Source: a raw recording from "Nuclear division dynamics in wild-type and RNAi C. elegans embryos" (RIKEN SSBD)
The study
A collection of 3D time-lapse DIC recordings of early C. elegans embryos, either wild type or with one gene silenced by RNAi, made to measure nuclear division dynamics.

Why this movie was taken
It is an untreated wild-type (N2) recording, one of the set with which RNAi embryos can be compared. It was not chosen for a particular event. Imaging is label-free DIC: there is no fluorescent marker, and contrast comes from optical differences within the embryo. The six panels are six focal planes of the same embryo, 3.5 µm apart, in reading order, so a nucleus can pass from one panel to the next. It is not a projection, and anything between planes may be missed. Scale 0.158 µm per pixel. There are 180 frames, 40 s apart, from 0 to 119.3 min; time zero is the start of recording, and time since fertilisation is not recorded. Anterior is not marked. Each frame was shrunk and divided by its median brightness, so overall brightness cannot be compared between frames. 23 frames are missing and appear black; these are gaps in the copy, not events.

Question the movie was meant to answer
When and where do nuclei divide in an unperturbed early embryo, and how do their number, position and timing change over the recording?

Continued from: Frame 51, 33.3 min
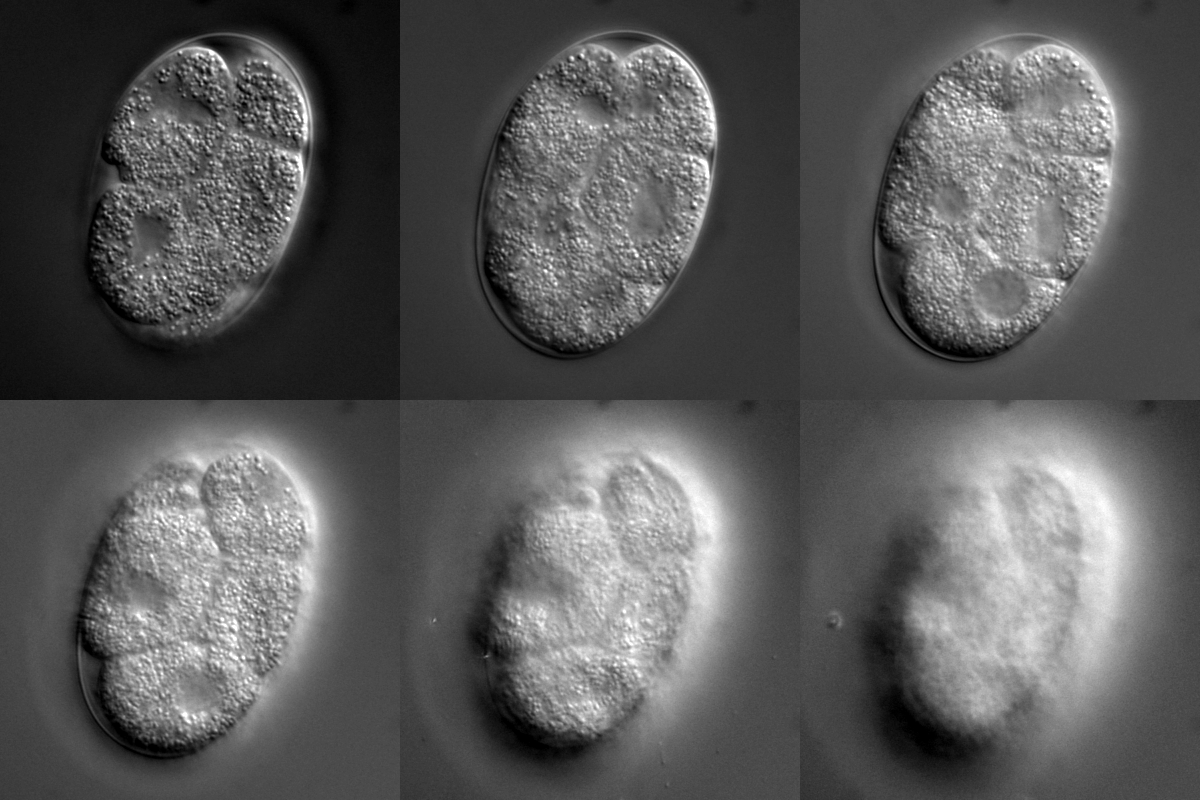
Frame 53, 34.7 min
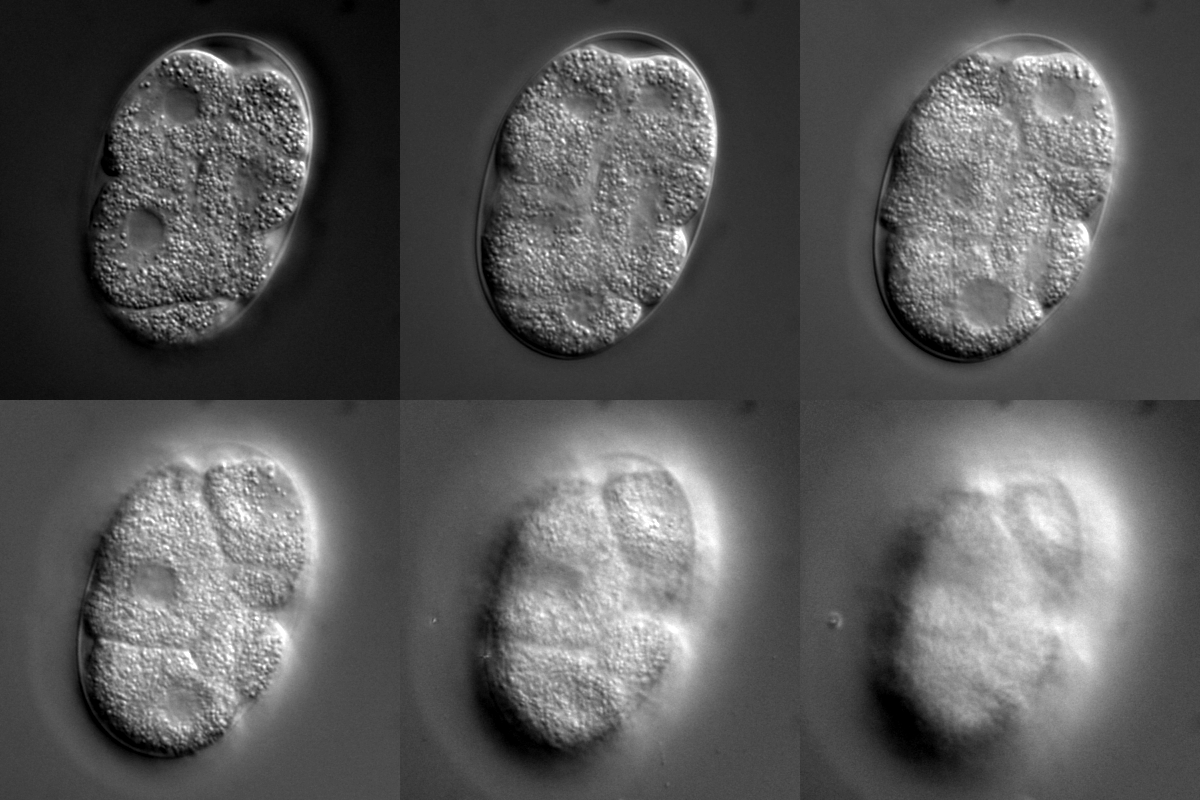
EMS has entered anaphase and begun cytokinesis, dividing along the embryo's long axis into future MS, anterior, and E, posterior. Its single long clearing at 33.3 min had given way by 34.7 min to smooth zones toward its two ends, fitting separated chromosomes and spindle poles. A furrow first became clear between 34.0 and 34.7 min as an indentation in the free margin, visible in several planes. On the inner side no cleft is clear, so the ring is probably ingressing mainly from the free surface, as in AB.

The posterior half of EMS now reaches further along P2, as expected if the elongating spindle is pushing it backward. P2's nucleus is still large and sharply outlined, so its division continues to lag.

The four AB granddaughter nuclei have rounded up and become distinct, a sign of envelope reassembly. ABa's daughters have flattened against each other, which shallows their anterior cleft and suggests that cortical tension is relaxing after cytokinesis.

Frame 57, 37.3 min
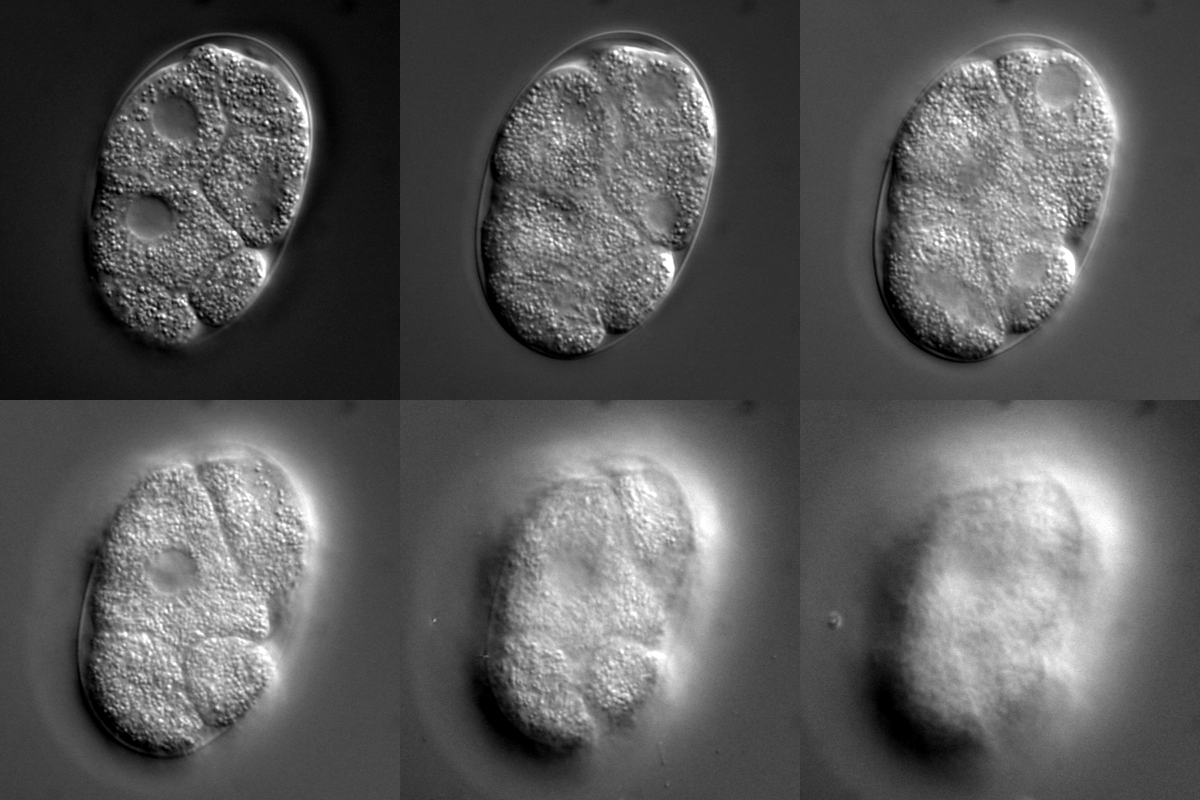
EMS has finished its visible cleavage, and the embryo now has seven cells, with P2 the last to enter mitosis. The EMS furrow had deepened from the free surface by 35.3 min, and by 36.7 min a notch and boundary separated MS from the smaller, more rounded E at the posterior. Both daughters already hold small nuclei, which are clearer by 37.3 min as envelopes probably reseal and import resumes.

P2's nucleus was still round at 35.3 min, but by 36.7 min its outline was ragged, and it is now an irregular oblique clearing, fitting envelope breakdown and spindle assembly. P2 therefore trails EMS by roughly three minutes, extending the AB-EMS-P2 order. It should divide into C and a smaller P3, but no furrow is visible and the spindle axis is uncertain.

The four AB nuclei have enlarged with smooth outlines, so those cells are in interphase. ABa's daughters have spread toward the anterior shell, nearly erasing their cleft, while E has rounded up beside P2.

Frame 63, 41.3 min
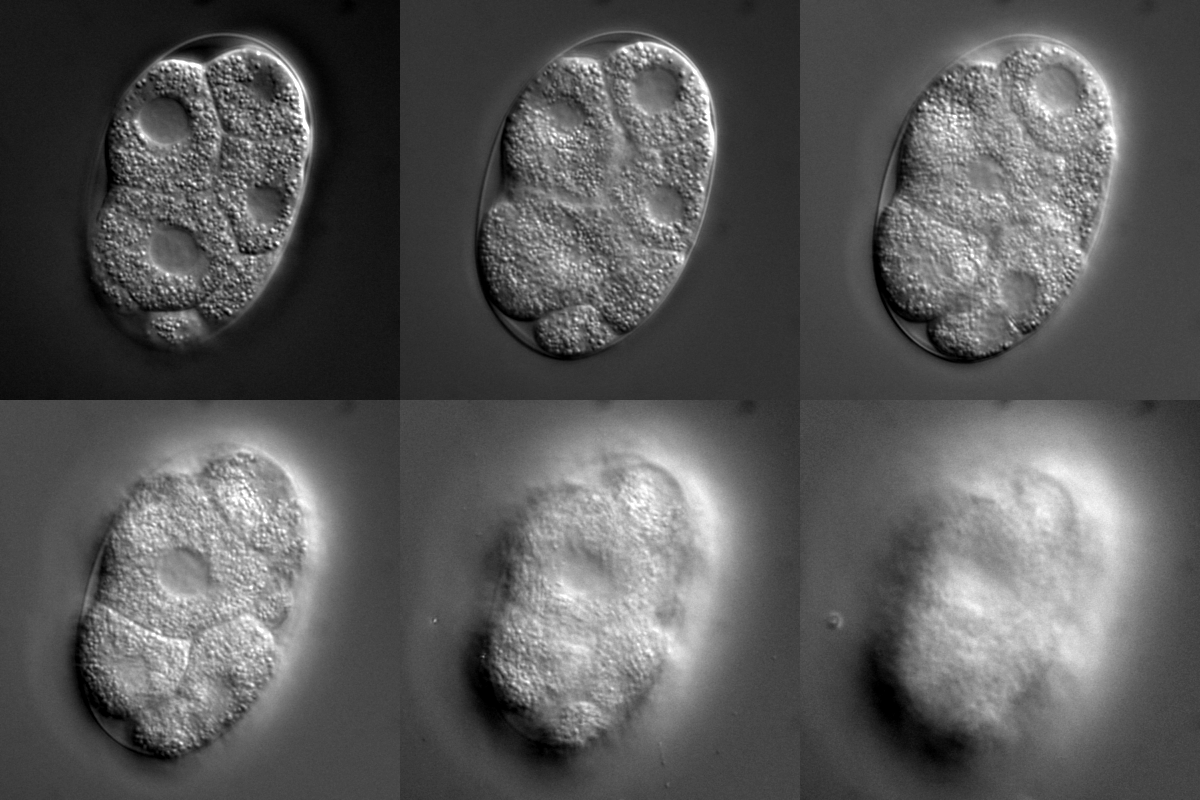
P2 has divided unequally, bringing the embryo to eight cells and resolving its uncertain spindle axis. A small lobe bulged at the posterior tip by 38.0 min, and by 39.3 min a cleft separated it from the larger cell in several planes. The small cell, probably the germline precursor P3, sits at the tip against E, while its sister C lies on the dorsal side. This oblique arrangement fits P2's known polarity reversal, which places P3 next to E, although DIC shows no polarity proteins. A smooth oval in C is probably its reforming nucleus; P3's is not clear.

The shallow ABp daughter has moved posteriorly, carrying its nucleus and spreading over territory E occupied in the shallowest plane. MS has followed, and the notch between MS and E has flattened, as expected when cortical tension relaxes after cytokinesis.

The four AB nuclei are large and still sharply bounded, so those cells remain in interphase, probably late. The cleft between the ABa daughters has reopened, perhaps as they begin rounding.

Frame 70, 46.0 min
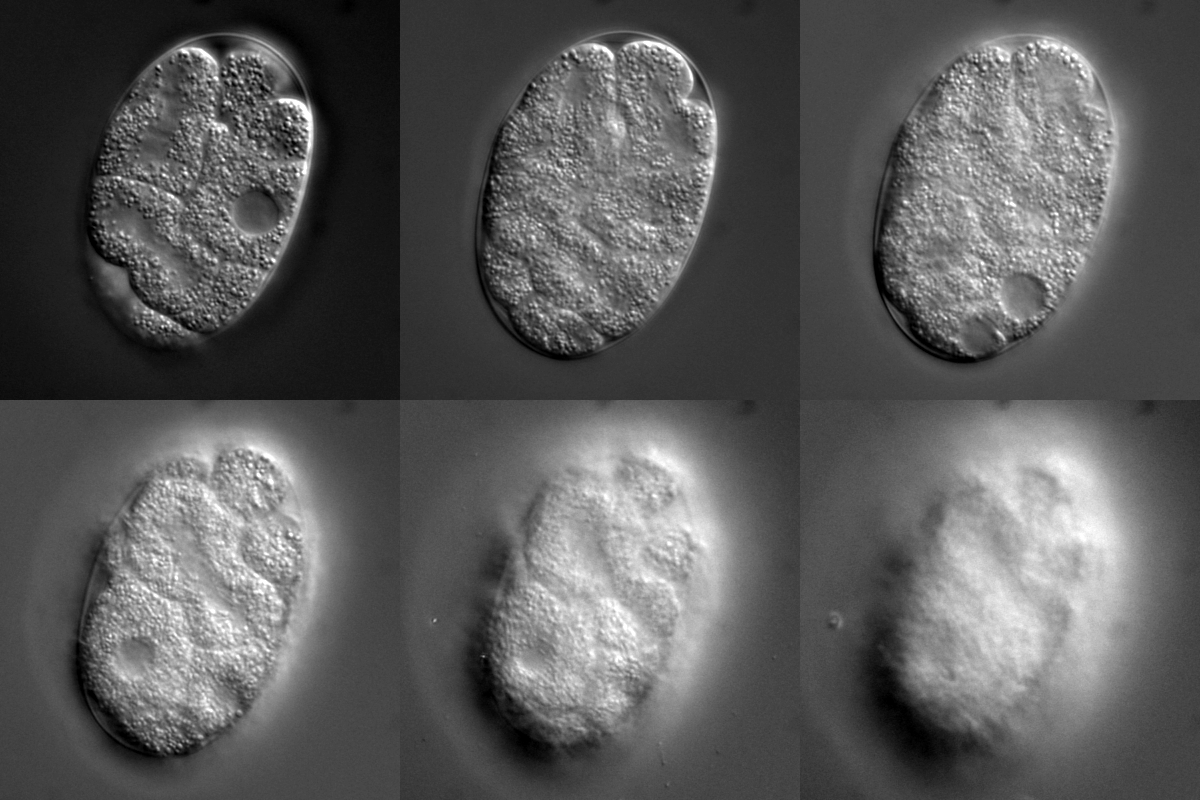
The four AB granddaughters have entered mitosis together, starting the next round of AB divisions while MS, E, C and P3 stay in interphase. Their nuclei were still sharply outlined at 42.7 min, but by 44.7 min all had become soft, stretched clearings, fitting envelope breakdown and spindle assembly. By 46.0 min the ventral-side ABa daughter is furrowing at its anterior-ventral margin. The shallow ABp daughter has granule-poor zones toward both ends and a dented dorsal-posterior margin, probably late anaphase with furrow onset; no division is clearly complete.

If deep is left, these are ABal and ABpr. The shallow ABa daughter, then ABar, is stretched at an angle to the roughly parallel axes of the other three. In other work, Wnt signalling from C sets this distinct ABar orientation; DIC shows only the geometry.

ABpr's elongation has spread it across posterior territory in the shallow plane. C's nucleus has rounded up, and P3's, previously unclear, now lies beside E's at the posterior tip.

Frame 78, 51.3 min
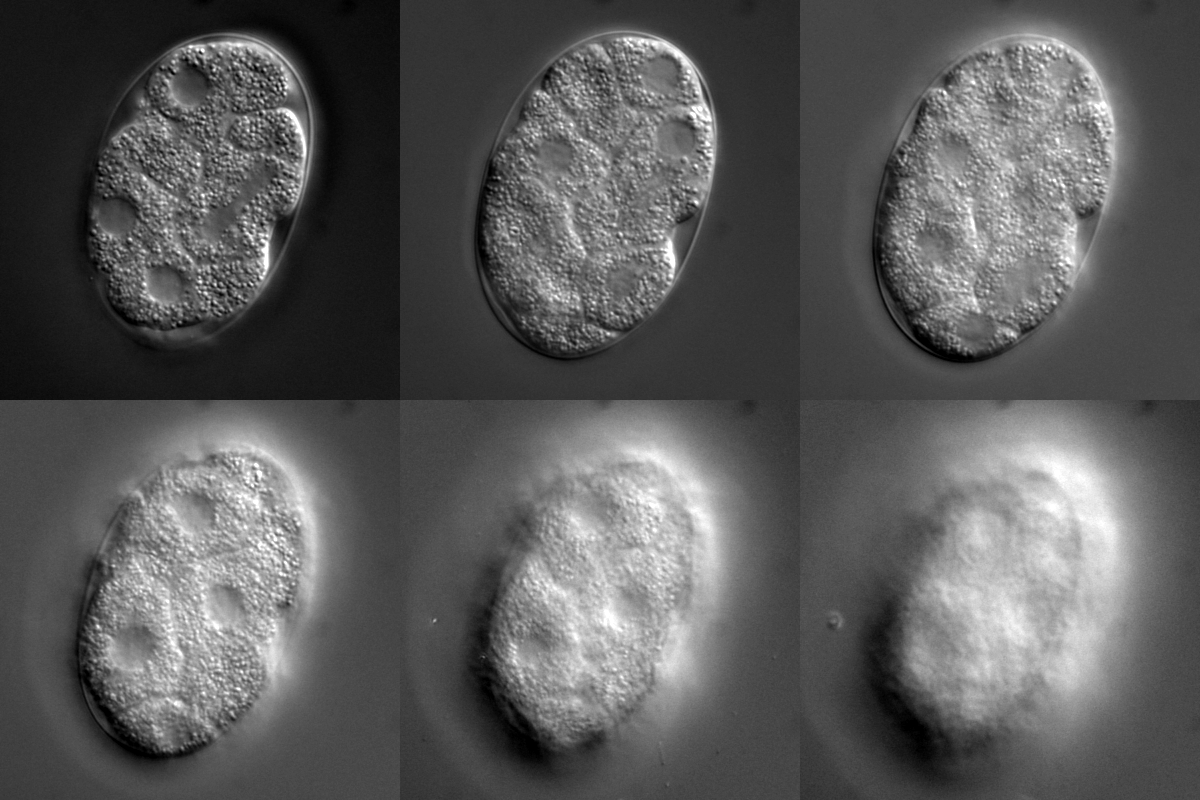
The AB lineage has finished its visible divisions, giving eight AB cells and a 12-cell embryo, and MS and E have taken the next turn in mitosis. Clear AB nuclei had begun to reappear by 48.0 to 48.7 min. All eight can now be found across the planes, two per former granddaughter, so this round stayed nearly synchronous. Their cells have flattened together, nearly erasing the anterior clefts as mitotic tension probably relaxes.

MS's nucleus was round until 48.7 min, ragged at 49.3 min and an oblique bar by 50.7 min, fitting envelope breakdown and spindle assembly. By 51.3 min the bar has lengthened and narrowed, so MS is probably in anaphase. E's nucleus has also lost its sharp outline, probably slightly later. A ventral notch has opened, probably at the MS-E border as both cells round up, although early MS furrowing could contribute.

C and P3 still hold distinct nuclei. The AB-to-MS lag is now about five minutes, wider than AB-to-EMS one round earlier.

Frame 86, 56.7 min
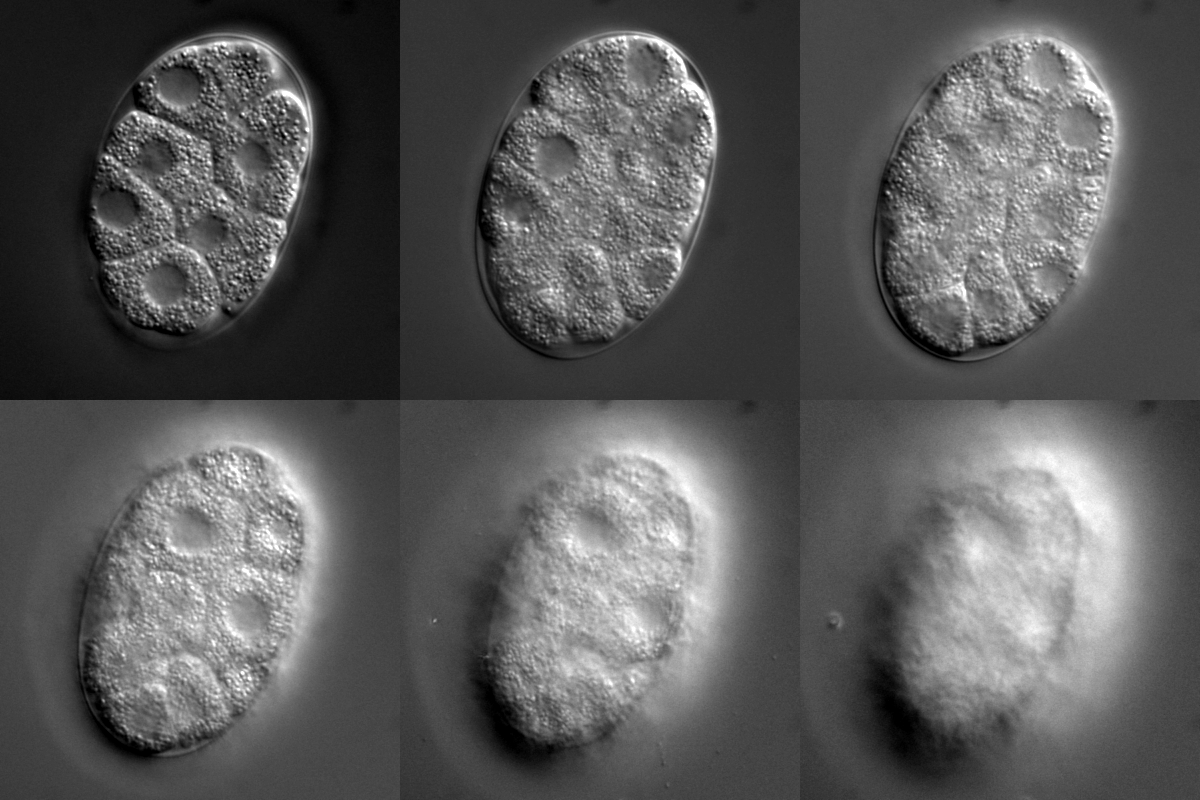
MS and E have divided, giving a 14-cell embryo, and C has probably now entered mitosis. MS cleaved just ahead of E: by 52.7 min a deep ventral cleft lay behind MSa and both MS daughters already held small nuclei, while E was still elongated with only a shallow posterior dent. By 53.3 min a deep cleft and two nuclei separated Ea from Ep as well. MSa and MSp have since enlarged their nuclei, and smooth clearings mark nuclei in Ea and Ep. The ventral clefts have flattened as the cells spread together, so cortical tension is probably relaxing.

One E daughter, probably Ep, has wedged between its sister and P3, which has shifted dorsally at the posterior tip. In other work, Ea and Ep later move inward to found the gut; here both remain near the ventral-posterior surface.

C's nucleus was still round at 54.0 min and faint at 54.7 min, then became a diffuse clearing by 55.3 min and an oblique one by 56.0 min, fitting envelope breakdown and spindle assembly about six minutes after MS's breakdown. No furrow is visible. P3 is undivided, and the eight AB cells remain in interphase with large nuclei, so the founder lineages continue to separate in time.

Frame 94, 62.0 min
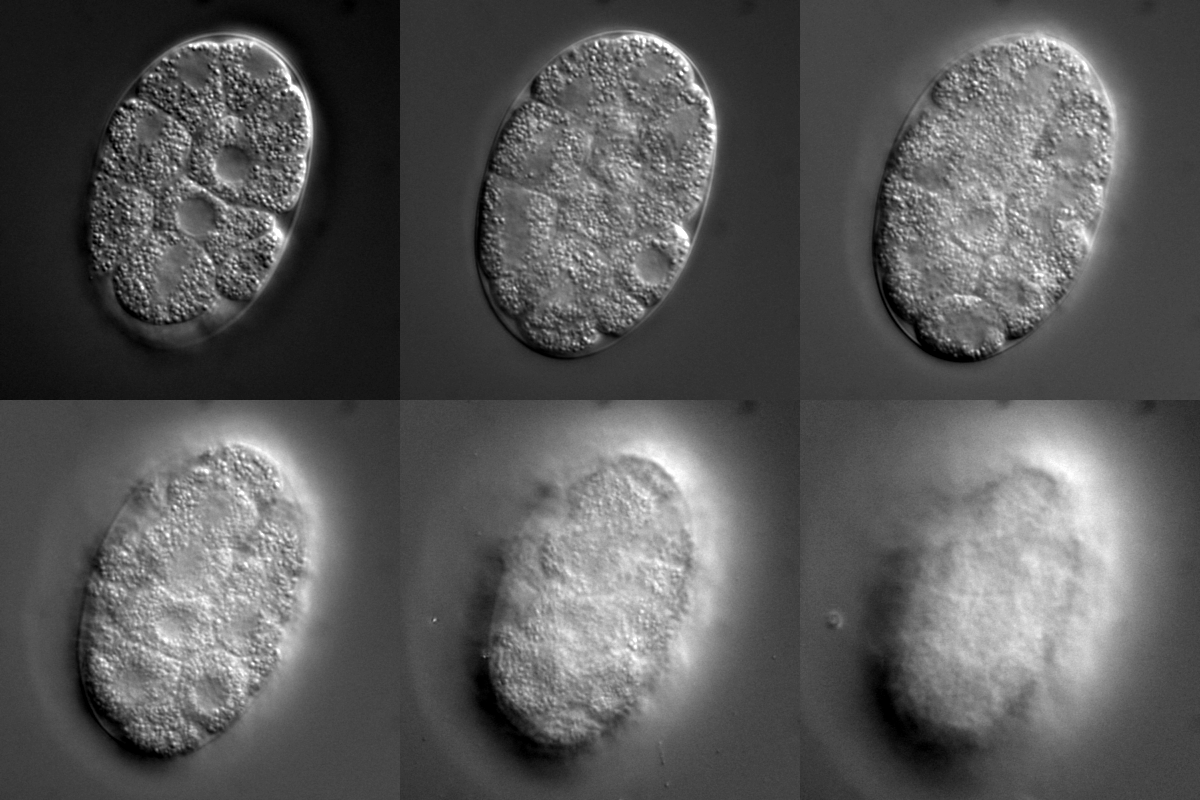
The AB lineage has entered its next mitotic round, again before most other lineages. Sharp AB nuclei persisted to 60.0 min, but by 61.3 min most had softened, and several are now stretched clearings, fitting envelope breakdown and spindle assembly. The large posterior shallow nucleus still had a recognisable outline at 61.3 min and became oblong only by 62.0 min, so synchrony is loosening slightly. No new AB furrow is clear. Successive AB breakdowns are roughly 14, 15 and 17 min apart, suggesting a lengthening cycle, probably through slower S phase.

C has divided: a boundary and a dorsal notch split its long clearing by 57.3 to 58.0 min, and two nuclei, Ca and Cp, are distinct by 60.0 min in the deeper planes, making 15 cells.

The two shallow ventral-side nuclei that stay sharp can be followed without a break from the MS division, so they are MSa and MSp, still in interphase. Ea and Ep also keep clear nuclei, Ea shallower and Ep deeper, both near the ventral-posterior surface, so internalisation is not evident. P3 is undivided at the posterior tip, but it has widened along the shell and its clearing has lost its round outline, so it may be entering mitosis with the AB cells.

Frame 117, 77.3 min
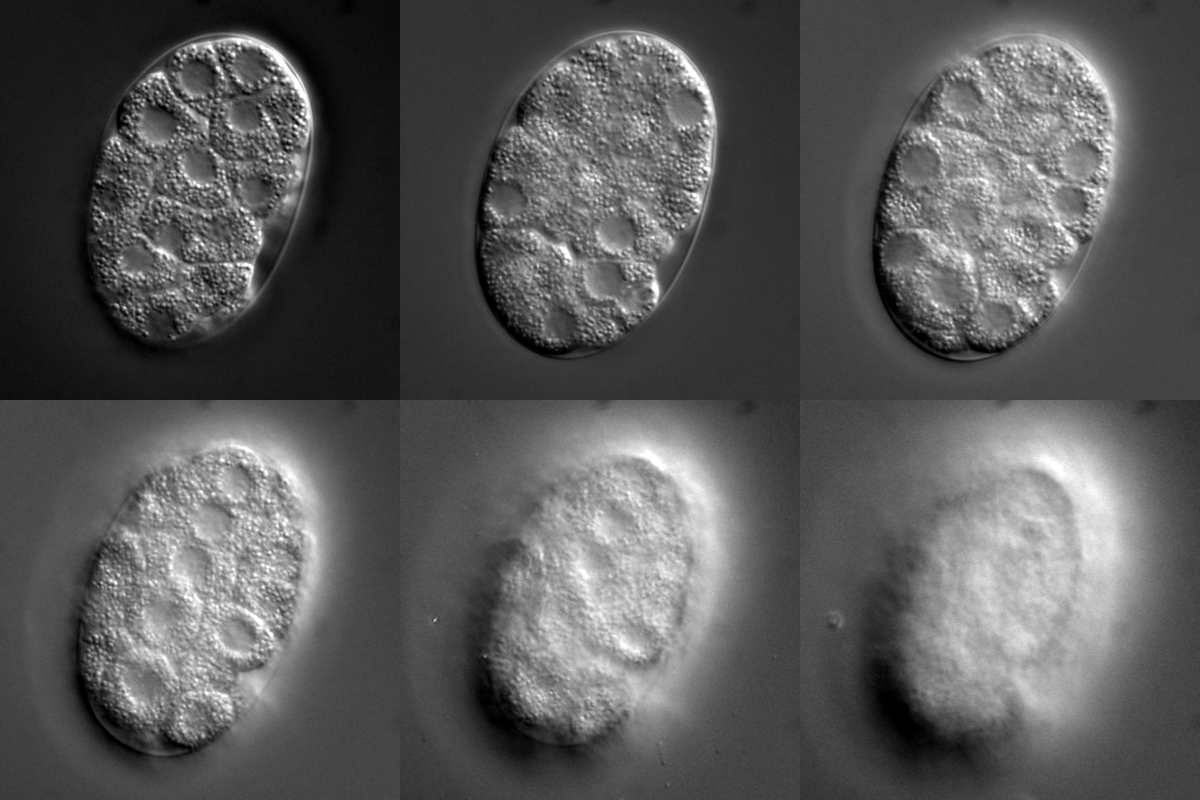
The AB, P3 and MS lineages have each divided, and the E cells have begun to withdraw from the ventral surface. Clear AB nuclei returned by 64.6 min, completing the 8-to-16 round. They remain smooth and round at 77.3 min, so their present cycle already nearly equals the last breakdown interval.

P3 divided almost together with the AB cells. It stretched along the posterior tip at 62.7 min, notched at 63.3 min, and by 64.0 min had split unequally into a larger dorsal cell, D, and a small ventral-posterior one, P4, the germline precursor.

MSa and MSp kept round nuclei until 69.3 min, formed spindle clearings by 70.7–71.3 min and gave four smaller nuclei by 74.6 min, about ten minutes behind AB. With Ca, Cp, Ea and Ep, this makes 26 cells, the stage at which gastrulation is known to begin (PMC3583717).

Beside the MS daughters, a gap opens under the shell from about 72 min as Ea and Ep draw inward. Ea's nucleus leaves the shallowest plane by 77.3 min and lies about 7 µm from its place at 65 min, away from the ventral shell. This fits apical actomyosin contraction, known from other work to strengthen as neighbouring mesoderm leaves mitosis (PMC3583717); full internalisation is not evident.

